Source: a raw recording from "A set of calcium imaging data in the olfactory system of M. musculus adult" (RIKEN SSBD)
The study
Two-photon GCaMP imaging in living adult mice of olfactory sensory neurons, their axon terminals in the olfactory bulb, and mitral/tufted cells, comparing activity during nasal airflow and during odors at several dilutions.

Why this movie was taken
It is one recording of that collection, not chosen for its content and possibly uneventful; the file name suggests a second limonene trial for a supplementary figure. The mouse is tracheotomized; GCaMP3 is imaged in mitral/tufted cells (dendrites in glomeruli, inferred). Odor: limonene 1:100 (inferred); artificial sniffing, one cycle per 0.6 s (inferred). Both panels show the same 509 x 509 µm field, 1.99 µm per pixel. Left: fluorescence in gray, fixed contrast, lightly smoothed. Right: dF/F against the mean of 48-53 s, blurred 4 µm: black no change, red +30%, yellow +80%, white +150% or more, blue -25%, cyan -50%. 88 frames, 0.429 s apart, 3-frame running mean, cover 39.9-77.3 s of an 81 s recording. Stimulus times are not recorded; onset near 55 s is inferred from other trials, offset unknown. No motion, bleaching or detector-offset correction. Single sniffs cannot be resolved; fast flicker or banding may be aliasing.

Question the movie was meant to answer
Does mitral/tufted cell calcium change around the inferred odor time, and if so where, when and in which direction?

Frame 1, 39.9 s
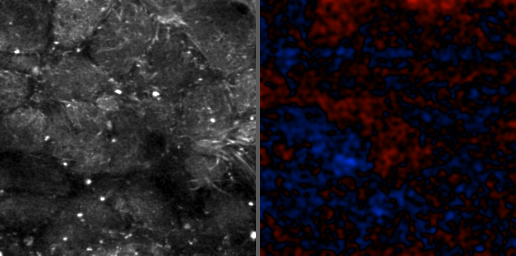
The mitral and tufted cells, the output neurons of the olfactory bulb, are filmed where their apical dendrites branch into tufts within glomeruli. The rounded, finely textured patches about 60-100 µm across, parted by darker seams, are probably single glomeruli; mouse glomeruli have a median effective diameter near 78 µm [PMC12686850]. The streaks running between or over some of them are probably dendrites or fibres. From other work, each glomerulus collects axons of sensory neurons sharing one odorant receptor. Their glutamate depolarizes the tufts and calcium enters, brightening GCaMP3, while periglomerular and other local interneurons can hold the same tufts down. Because sensory neurons can also respond to airflow pressure, the artificial sniffs may drive these circuits before any odor arrives. Limonene will then test which glomeruli gain calcium and which lose it.

About 15 s before the inferred onset, the tufts sit near their reference level but not uniformly. A dim central pocket of neuropil, the top edge and the finely textured upper-left glomerulus are raised by roughly 7-13%. In the large bright glomerulus left of centre the upper rim is raised and the lower part lowered, each by about 7%. Such differences suggest ongoing, possibly airflow-driven activity, though one frame cannot exclude slow drift or tissue motion. The thin bands crossing several glomeruli are more likely sniff-scan aliasing than local signalling.

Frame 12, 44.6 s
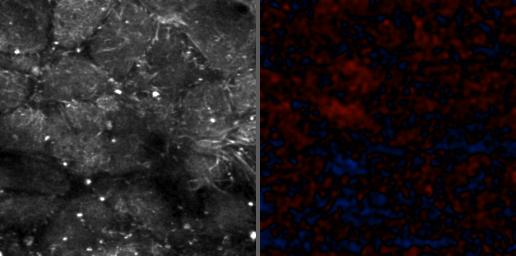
Before the inferred odor onset, the mitral and tufted cells show weak, unsettled calcium fluctuations with no lasting shift. Tufts along the upper rim of the bright glomerulus left of centre, and in the dim central pocket beside it, stay about 6-8% above reference until about 43.3 s. The rise has mostly faded by 43.8 s, and at 44.6 s only the upper rim and the neuropil just above it are raised again, by about 9% in the rim. The lower part of the same glomerulus loses its early dip within about half a second, is raised by about 5% at 43.8 s, then returns to slightly below baseline.

Upper rim and lower part thus behave like separate units. Together they span more than 100 µm, so two adjoining glomeruli, or two sets of tufts within one, are possible. Such quick reversals make slow drift a poor explanation. Airflow-driven sensory input, working against local inhibition, could move tufts both ways. A 0.6 s sniff sampled every 0.429 s can masquerade as a roughly 1.5 s rhythm, but the three-frame mean should damp it to about a fifth. The limonene response must exceed these small swings and persist in the same glomeruli.

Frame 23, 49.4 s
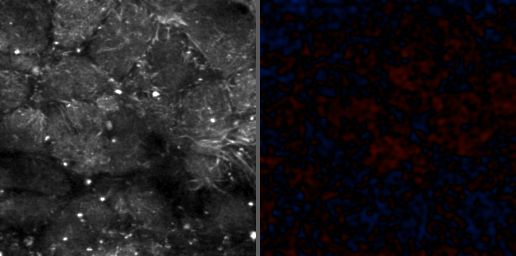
Still before the inferred onset, the mitral and tufted cells continue weak activity that differs between glomeruli, with no lasting shift in calcium. Tufts in the upper rim of the glomerulus left of centre rise to about +12% at 45.1 s, stay about 5-8% up until 47.6 s, dip slightly at 48.5 s and are barely raised at 49.4 s. The lower part of the same glomerulus goes its own way, slightly raised at 46.8 s but lowered at 47.6 s. A dim glomerulus-sized patch in the lower right corner rises to about +9% over 45.5-47.2 s and is back at baseline by 48.1 s.

Rises lasting 2-3 s are harder to explain by a 1.5 s alias alone, so slower ongoing activity probably contributes, perhaps airflow-driven input shaped by local inhibition. Small focal shifts could still mimic it, especially in the dim patch, where a little light makes a large fraction. The calmer state at 48.5-49.4 s is partly built in, because these frames belong to the reference.

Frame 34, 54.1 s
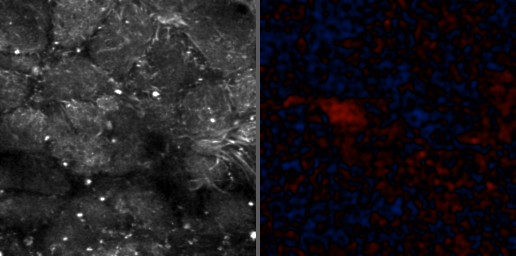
Tufts in the upper rim of the glomerulus left of centre gain calcium at the end of this interval, most probably in another burst of their ongoing activity. They stay near baseline through 53.2 s, then rise to about +6% at 53.6 s and +11% at 54.1 s, with a thin, weaker rise along the upper edge of tissue to the left. That is no larger than their swing near 45 s, and the same tufts show isolated swings of 9-12% before odor in two repeat trials. A spontaneous or airflow-driven burst therefore explains it without limonene, although an early trace of odor cannot be excluded from this interval alone. The burst stops at a straight upper border that matches the anatomical edge of this glomerulus, so its shape need not come from the scan. Averaging with the next frame could make the rise appear up to 0.43 s early and smaller than it is.

Before this, the dim central pocket dips by about 5-6% at 52.4-53.2 s and recovers by 54.1 s, so it gives no evidence of lasting inhibition.

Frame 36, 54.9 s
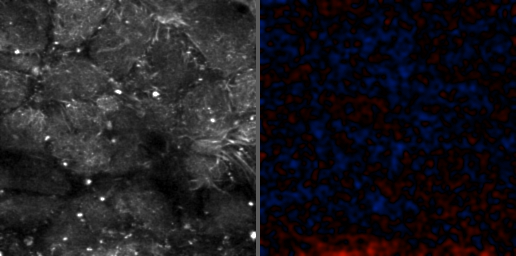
The upper-rim tufts of the glomerulus left of centre lose their extra calcium within about 0.9 s, while tufts at the bottom edge of the field abruptly gain it. In the rim the rise weakens to about +6% at 54.5 s and is at baseline by 54.9 s. Such brevity fits a spontaneous or airflow-driven burst rather than a limonene response.

The bottom-edge rise is a better candidate for odor onset. It spans about two-thirds or more of the field's width at 54.9 s, crossing more than one glomerulus's breadth, and reaches about +10-15%, with local peaks just above +20%. Because each frame averages in the next one, limonene-evoked input may have reached the tufts as that next scan was finishing its last lines, before the rest of the field was sampled again. The lowest tufts also rise first, in the same frame, in two repeat trials, and the tissue has not moved measurably, so a stimulus-locked response is much likelier than a shift at this edge. If odor is responsible, responses should next appear in glomeruli higher in the field and outlast a second.

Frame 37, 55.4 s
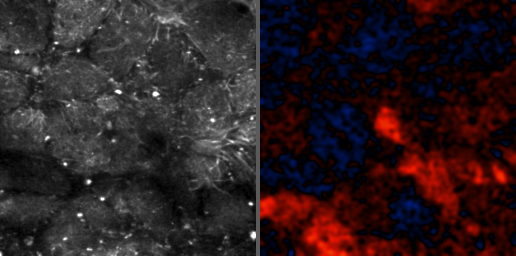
Mitral and tufted cells now gain calcium in several separate places at once, as expected if limonene-evoked sensory input has arrived. Tufts in the lower-left glomeruli, a compact patch of central neuropil, and a broad strip running down and right from it rise to roughly +20-35%, with smaller foci among the right-hand fibres and at the top edge. The compact patch lies beside the glomerulus that was bursting before odor, not within it. This spread above the bottom edge strengthens the odor-onset reading, and with no measurable tissue shift, motion is a poor explanation. The running mean probably still understates the rise, while the strip's dim tissue inflates its percentage.

The brighter glomerulus left of the compact patch and a dim patch below the strip fall by about 3-5%. Their boundaries with rising neighbours fit periglomerular or other lateral inhibition, or odor-suppressed sensory input, but dips this small are within earlier swings and must persist. Most upper glomeruli remain near baseline or slightly low, so the response is selective so far.

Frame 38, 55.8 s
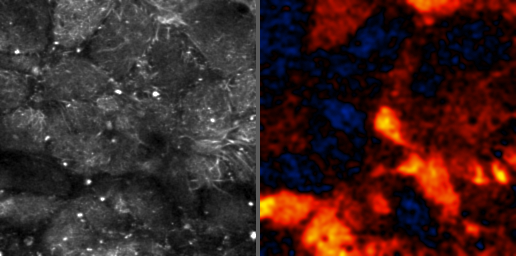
The limonene response, if that is what this is, strengthens in the same tufts and recruits further glomeruli. Calcium in the compact central patch, the upper strip and the lower-left glomeruli at least doubles its rise, to about +45-70%, well above any earlier swing. Because the running mean spreads a sudden step over three frames, this growth may reflect one abrupt barrage of sensory input, with GCaMP3's own lag, as much as continuing build-up.

The finely textured glomerulus at the upper left now rises to about +15% within its own outline while its neighbours stay flat or slightly low, as expected if receptor-specific axons drive its tufts. The top-edge tufts jump from about +10% to +40%, and a small new focus appears between the lower-left glomeruli and the dim patch.

That dim patch remains weakly lowered beside rising tufts, so inhibition there stays plausible. The dip in the glomerulus left of centre shrinks to its upper part, weakening the case for suppression of the whole glomerulus.

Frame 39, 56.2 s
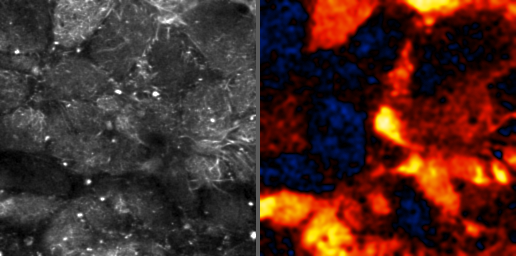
The limonene-like response keeps building in nearly all excited glomeruli, but at unequal speed, so mitral and tufted cell tufts do not all follow one time course. The compact central patch averages about +90%. Its steps since 55.4 s, about 26, 29 and 37 points, are close to what the three-frame mean would make of one abrupt calcium jump, though some real build-up is likely. The upper strip climbs from about +53% to +75% and the top-edge tufts from about +40% to +90%. The upper-left glomerulus brightens throughout its outline to about +36%, and a column of fibres and puncta between upper glomeruli, faint before, reaches about +20-35%. The lower strip and the inner part of the lower-left glomerulus gain only 8-10 points, perhaps because their sensory input peaked earlier.

The glomerulus left of centre now dips over most of its area again, so the whole-glomerulus suppression I doubted is back in play. Its sharp border beside the strongly active patch fits lateral inhibition through local interneurons, or reduced airflow-driven input. At about -5%, the dip is no deeper than pre-odor swings and still needs to last.

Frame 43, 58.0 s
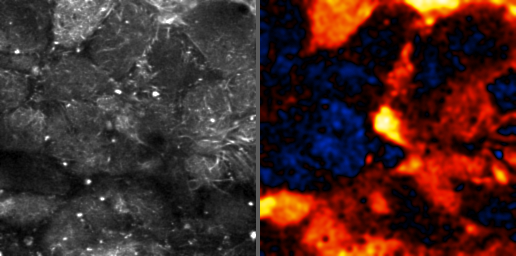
The limonene-like response splits into sustained and fading glomeruli, so adaptation or inhibition probably differs between them. Tufts in the compact central patch peak at about +110% by 57.1 s, near +140% in its core, and lose only about a tenth by 58.0 s. The upper-left glomerulus peaks at about +53% at 56.7 s and then holds near +45%, and the top-edge neuropil stays above +100%, which favours continuing sensory drive over a single burst. By contrast, the strip falls by about a third, the rounded lower-left glomerulus drops from about +70% to +37%, and the tufts at the left edge decline less. Mitral cells commonly adapt during prolonged odor in other work, though over longer times [PMC5719977]. GCaMP3 decay limits how fast calcium can appear to fall, but not why neighbours differ.

The glomerulus left of centre remains below baseline throughout, from about -3% at 57.1 s to -7% at 58.0 s, and the dip spreads to tissue on its left. The dim pocket under the central patch, weakly raised at first, also slips below baseline. This persistence strengthens the case for suppression, by lateral inhibition or reduced sensory input. The dim patch below the strip returns to baseline, so my suggestion of inhibition there now looks weak.

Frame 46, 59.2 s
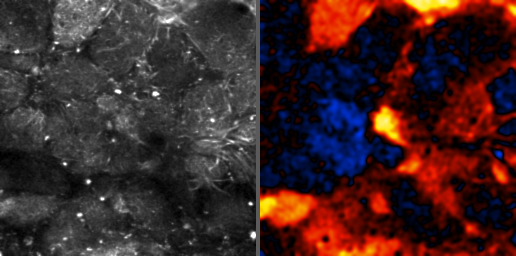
The mitral and tufted cell response wanes in several glomeruli while suppression deepens beside it, so the balance is shifting without a wholesale end to the response. The compact central patch falls from about +100% to +80%, more than a quarter below its peak. Tufts in the upper-left glomerulus slip from about +46% to +36%, and the fibre column above the central patch fades to roughly half its rise. The strip also weakens, and the right-hand glomerulus dims after 58.4 s. The left-edge and top-edge tufts lose only about a tenth. Sensory adaptation or presynaptic inhibition of axon terminals could produce such uneven decline.

The glomerulus left of centre sinks further, from about -7% to -11%, now clearly below its pre-odor swings, and a weak dip spreads in the dim glomerulus right of the fibre column. Suppression growing as nearby excitation eases argues against inhibition that simply tracks the central patch; slower lateral inhibition or reduced airflow-driven input fits better. In other work, mitral and tufted suppression usually came with reduced glutamate input [PMC8059884], which favours the second. A slight focal drift could add to the general downward shift, but not easily explain the sharp glomerular borders.

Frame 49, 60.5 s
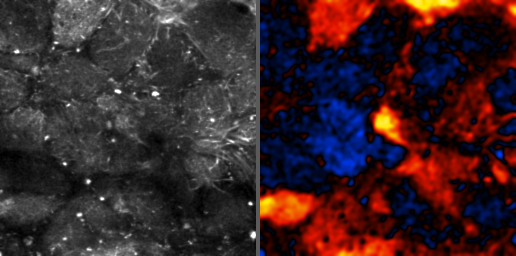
The mitral and tufted cell response has moved into a steady decline, with excitation easing in every active glomerulus while suppression holds and spreads weakly. Tufts in the compact central patch fall from about +80% to +67%, yet remain strongly active, as do those at the left and top edges near +70-80%, so sensory drive probably continues there. The upper-left glomerulus, the lower-left neuropil and the small focus beside the dim patch fade gradually, without the synchronous drop expected if odor input had stopped everywhere; slow GCaMP3 decay could blur such an end, however.

The glomerulus left of centre stays near -12% instead of sinking further, and the lowered area now includes more neuropil to its left and the small pocket under the central patch, near -7%. The dim patch below the strip dips again, by only about 4-5%, so inhibition there is possible after all, although its late timing suggests slow inhibition or reduced airflow-driven input. Slight focal drift or bleaching could contribute to these weak, widespread dips, since several glomeruli without a response are also about 4-5% low.

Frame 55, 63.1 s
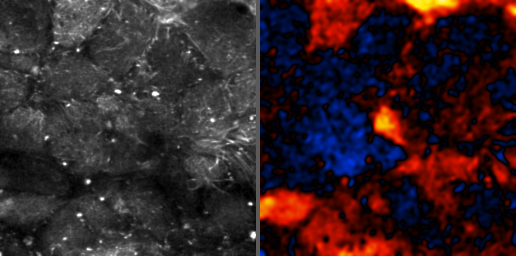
The mitral and tufted cell response keeps shrinking, now most clearly in the compact central patch, whose tufts fall from about +67% to +43% by 62.3 s, then partly recover to about +53%. That rebound, with the top-edge tufts still near +75% and the left-edge and upper-left glomeruli declining more slowly, looks more like adapting sensory drive or growing presynaptic inhibition than limonene ending everywhere. GCaMP3 decay after a shared offset should have carried all of them down together. The lower part of the strip and the right-hand glomerulus also fade, while the strip's upper part holds near +28%.

In the glomerulus left of centre, suppression eases a little after about 62.3 s, mostly in its upper half, which goes from about -11% to -7%. Its lower part stays near -12 to -14% and the pocket under the central patch near -8%. Such partial recovery argues against steady bleaching as the main cause of the dip. Relief of lateral inhibition as neighbouring excitation wanes, or returning airflow-driven input, could explain it, but the change is small and needs to persist.

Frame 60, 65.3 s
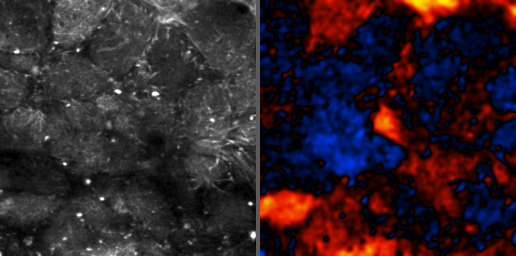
The mitral and tufted cell response continues its slow, uneven decline while suppression persists, strongest in the lower part of the glomerulus left of centre. That lower part falls back to about -15% at 64.0 s and stays near -12 to -15%. The upper half keeps its easing, near -7 to -9%, through 65.3 s, so the two parts again follow separate courses. Tufts in the compact central patch slide from about +53% to +40% over the same time. Because the lower part does not recover as this neighbour weakens, its suppression does not simply follow the neighbour's excitation. Sustained local inhibition or reduced airflow-driven input remains plausible.

The upper strip fades from about +28% to +16% and the top-edge tufts from about +77% to +63%, whereas left-edge tufts change little and the upper-left glomerulus wavers between about +16% and +27%. About 10 s after the apparent onset, some glomeruli thus probably still receive sensory drive, with no shared drop to mark odor offset. Very weak dips also grow at the right edge and lower right; widespread inhibition could cause these, but slight bleaching or focal drift could too.

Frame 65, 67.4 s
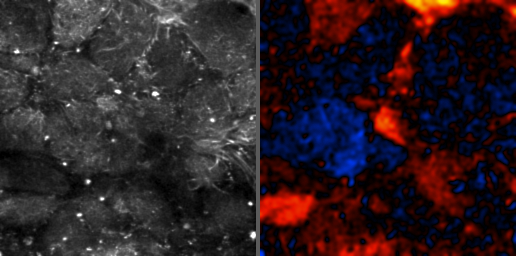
Excitation of the mitral and tufted cells wanes slowly until 67.0 s, then drops abruptly in the lowest tufts, perhaps the first sign that limonene is leaving. Between 67.0 and 67.4 s, bottom-edge tufts fall from about +33% to +21%, left-edge tufts from about +42% to +28%, and the rounded lower-left glomerulus halves. The compact central patch, top edge and upper-left glomerulus lose only a few points. The odor onset also appeared first in the last-scanned lines, so drive may have ended while the scan was in the lower field. The dim glomerulus above the lower-left one rises slightly at the same moment, which a uniform dimming would not do.

The glomerulus left of centre deepens to about -14% at 65.7 s, as its upper half loses the earlier easing, then recovers to about -10% at 67.4 s. By then the weak dips in upper glomeruli, at the right edge and at the lower right have largely faded. That recovery makes bleaching a poor explanation for them and fits fluctuating inhibition or airflow-driven input, or a small focal shift.

The fibre column above the central patch weakens until 66.6 s, then rebounds to about +10-20%, along with a small focus beneath it. Renewed local input is possible, but thin fibres are especially sensitive to slight motion.

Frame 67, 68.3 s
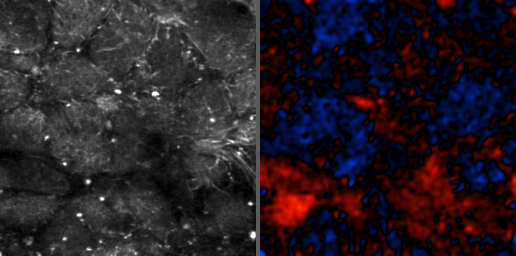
The mitral and tufted cells abruptly lose calcium in most of the active glomeruli, the drop that began in the lowest tufts now sweeping the whole field, about 12-13 s after the response began. Within about 0.9 s, tufts at the top edge fall from about +58% to near baseline, and the compact central patch falls from about +34% to +6%. The bottom-edge and left-edge tufts and the fibre column also collapse. Withdrawal of sensory drive at limonene offset fits best, with the running mean smearing the step. The same drop comes at the same time in two repeat trials, and the field stays in register, so tissue motion is a poor explanation.

The inner part of the lower-left glomerulus still holds near +27%, and the strip's lower part persists, perhaps through slower decay or lingering input. The dim glomerulus just above it instead gains calcium, to about +10%, as does the dim patch below the strip. This looks like an off response or release from inhibition; off responses occur in cells around mouse glomeruli [PMC3578271]. The upper-left glomerulus swings from about +12% to -7% and a dip strengthens in the right-hand glomeruli, suggesting post-odor inhibition or weakened airflow-driven input. Suppression left of centre only halves, so it outlasts most of the excitation of the central patch.

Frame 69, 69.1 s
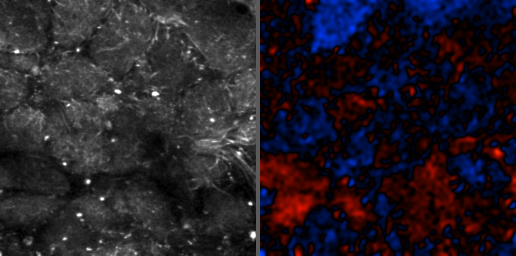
The fall in mitral and tufted cell calcium persists and now overshoots in formerly excited glomeruli, which strengthens the reading of odor offset. Tufts of the upper-left glomerulus sink to about -13% within a sharp outline, and neuropil along the top edge drops to about -12%. GCaMP3 decay alone would stop at baseline, so these tufts are probably held down by lingering inhibition, or their adapted sensory neurons respond less to airflow. In other work, weakened glomerular responses after long odor traced mainly to sensory-neuron adaptation [PMC4585128].

Meanwhile suppression eases in the glomerulus left of centre. Its upper rim returns to baseline or slightly above, while its left and lower parts stay weakly lowered. The dim pocket under the central patch rises just above baseline and the right-hand glomerulus recovers partly. These opposite changes argue against bleaching or a uniform brightness shift, though a local focal shift could still contribute.

The left-edge tufts have now lost all their extra calcium, but the inner part of the lower-left glomerulus fades only to about +18%. The dim glomerulus above it stays near +10% and the strip's lower part near +8%, so slow clearance of calcium or residual input probably outlasts the odor there.

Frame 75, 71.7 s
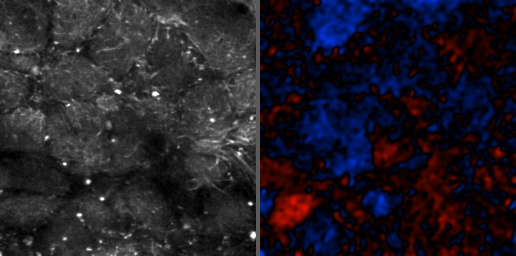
The mitral and tufted cells have not simply returned to rest about 3-4 s after the apparent odor offset: neighbouring glomeruli keep opposite, outlined after-states. Tufts in the inner part of the lower-left glomerulus stay near +20-25% while the dim glomerulus above them fades and the left-edge tufts sink to about -8%, so GCaMP3 decay alone is an unlikely cause. Lingering odor, persistent firing or slow calcium clearance is more plausible. The upper-left glomerulus remains near -12 to -13%, consistent with lasting inhibition or weakened airflow-driven drive.

The compact central patch stays at or just below baseline. Suppression has spread again across the glomerulus to its left by 70.0 s, to about -7%, so the easing I reported there was temporary. It weakens near 70.9 s and returns by 71.7 s, perhaps from fluctuating inhibition or sniff aliasing.

The dim pocket under the central patch does the opposite. Lowered by about 8% during the odor, it now rises to about +11% and holds, as expected of release from inhibition or returning airflow-driven input. The small focus between the lower-left glomeruli and the dim patch, excited during odor, meanwhile sinks to about -14%, another switch from excitation to suppression. A shift of the field in its plane predicts neither change.

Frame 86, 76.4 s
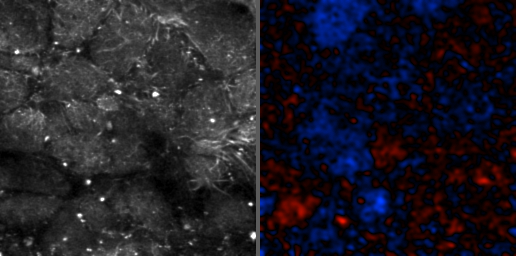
About 8-9 s after the apparent odor offset, the mitral and tufted cells are still relaxing glomerulus by glomerulus. Tufts in the inner part of the lower-left glomerulus hold near +20% until 73.0 s, then decline gradually to about +12%. So slow a tail exceeds what GCaMP3 decay should leave, so residual odor or fading persistent firing is more likely.

The upper-left glomerulus stays near -12% within its outline, with little recovery. Its inhibition or weakened airflow-driven input therefore lasts many seconds, though a lasting local focal shift is not excluded.

Suppression left of centre is clearest, about -8%, at 73.0-74.7 s, then eases by 76.4 s, mainly in its upper part. Earlier easings there reversed, so this need not be final recovery. The dim pocket under the central patch stays raised by about 5-13% throughout, while the formerly excited small focus dips further, to about -19% at the end, so no common brightness drift explains both. A punctum near that focus brightens from 75.6 s, perhaps a locally active process, but the field shifts by about half a micrometre over the same time, so slight movement accounts for at least part of it.

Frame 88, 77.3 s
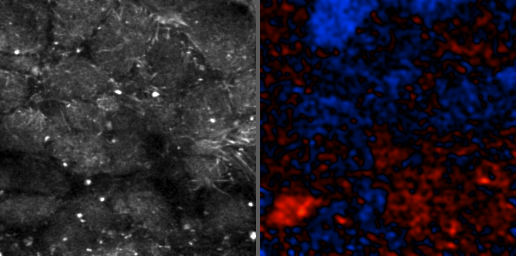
About 9-10 s after the apparent odor offset, the mitral and tufted cells show no trustworthy new event, and the earlier after-states remain. The inner lower-left tufts jump from about +12% to +22%, the dim tissue at the lower right and the dim patch below the strip rise weakly, and the upper-left glomerulus deepens from about -11% to -16%. These changes split the field into a raised lower half and a lowered upper half, along the scan direction, and the last frame averages fewer scans than the rest. Sniff-scan aliasing is therefore the likeliest cause, and this one frame does not show that the lower-left tail is being renewed by firing.

The glomerulus left of centre obeys the same split: its lower part returns near baseline while its upper part dips again, so no lasting recovery or relapse can be read from it. The pocket under the central patch stays raised near +8%, and the dip in the formerly excited small focus shrinks. Local circuits thus remain unsettled when the movie ends, with the upper-left glomerulus showing the clearest lasting suppression and the inner lower-left tufts the clearest lasting excitation.

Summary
Sensory axons excite mitral and tufted cell tufts in glomeruli, while local interneurons can restrain them, so GCaMP3 reports the balance of drive and inhibition. Before about 54 s, the tufts showed only weak, shifting activity of about 5-12%, possibly driven by airflow. It was most visible in the upper rim of the glomerulus left of centre, whose brief burst at 54.1 s was probably not odor. From 54.9-55.4 s, calcium rose in several separate glomeruli. A compact central patch beside that glomerulus averaged about +110% by 57 s, and the upper-left glomerulus peaked at about +53% at 56.7 s. The strip below the central patch peaked early and faded, while top-edge tufts stayed near +60% or above until about 67 s, so sensory adaptation or presynaptic inhibition probably differed between glomeruli. The glomerulus left of centre sank to about -12 to -14%. Between 67.0 and 68.3 s most excitation collapsed, lowest tufts first, suggesting odor offset about 12-13 s after onset. The upper-left glomerulus then fell to about -13% and stayed there to the end. Inner lower-left tufts remained raised, and the pocket under the central patch rose above baseline.

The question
Largely answered. Calcium clearly changes near the inferred onset, and in both directions. At 39.9 s the swings are weak; at 55.4 s the central patch, the strip below it, lower-left glomeruli and, faintly, top-edge tufts are rising together. At 59.2 s strong excitation, now including the upper-left glomerulus, sits beside suppression left of centre. At 68.3 s most excitation has gone, and at 77.3 s upper-left suppression and inner lower-left excitation persist. Two repeat limonene trials show the same rise, suppression, collapse and upper-left overshoot, in the same places and within about a frame, so these are locked to the stimulus. Without a stimulus record or blank trial, odor cannot be separated from other valve or airflow changes. In-plane motion stays below one micrometre and does not explain the main changes. A focal shift or bleaching could add a few percent to the dips, and uncorrected detector offset makes the percentages approximate.

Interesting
First, the upper-left glomerulus switches from excited to suppressed for about 9 s, in all three trials. This could be lingering inhibition or adapted sensory neurons answering airflow less; post-odor weakening has been traced to sensory neurons elsewhere [PMC4585128]. I am confident of the change, less of its cause. Imaging sensory terminals alongside tufts, with airflow stopped after odor, would separate these.

Second, the glomerulus left of centre, active before odor, is suppressed as neighbouring excitation eases (58-60 s) and partly stays so afterwards. The pocket beside it is also lowered during odor but rises above baseline after it. Slow lateral inhibition could explain this, but reduced glutamate input is common in such suppression [PMC8059884]; confidence is moderate. Odor without airflow pulses and local GABA receptor block would test it.

Third, around offset the inner lower-left tufts stay raised while the dim glomerulus above them gains about 10%, in all three trials. Residual odor, persistent firing or an off response is possible; confidence in the events is good, in the causes low. The late rise at 77.3 s is probably scan aliasing. Measuring odor at the nose, recording mitral cell spikes and imaging faster would help.

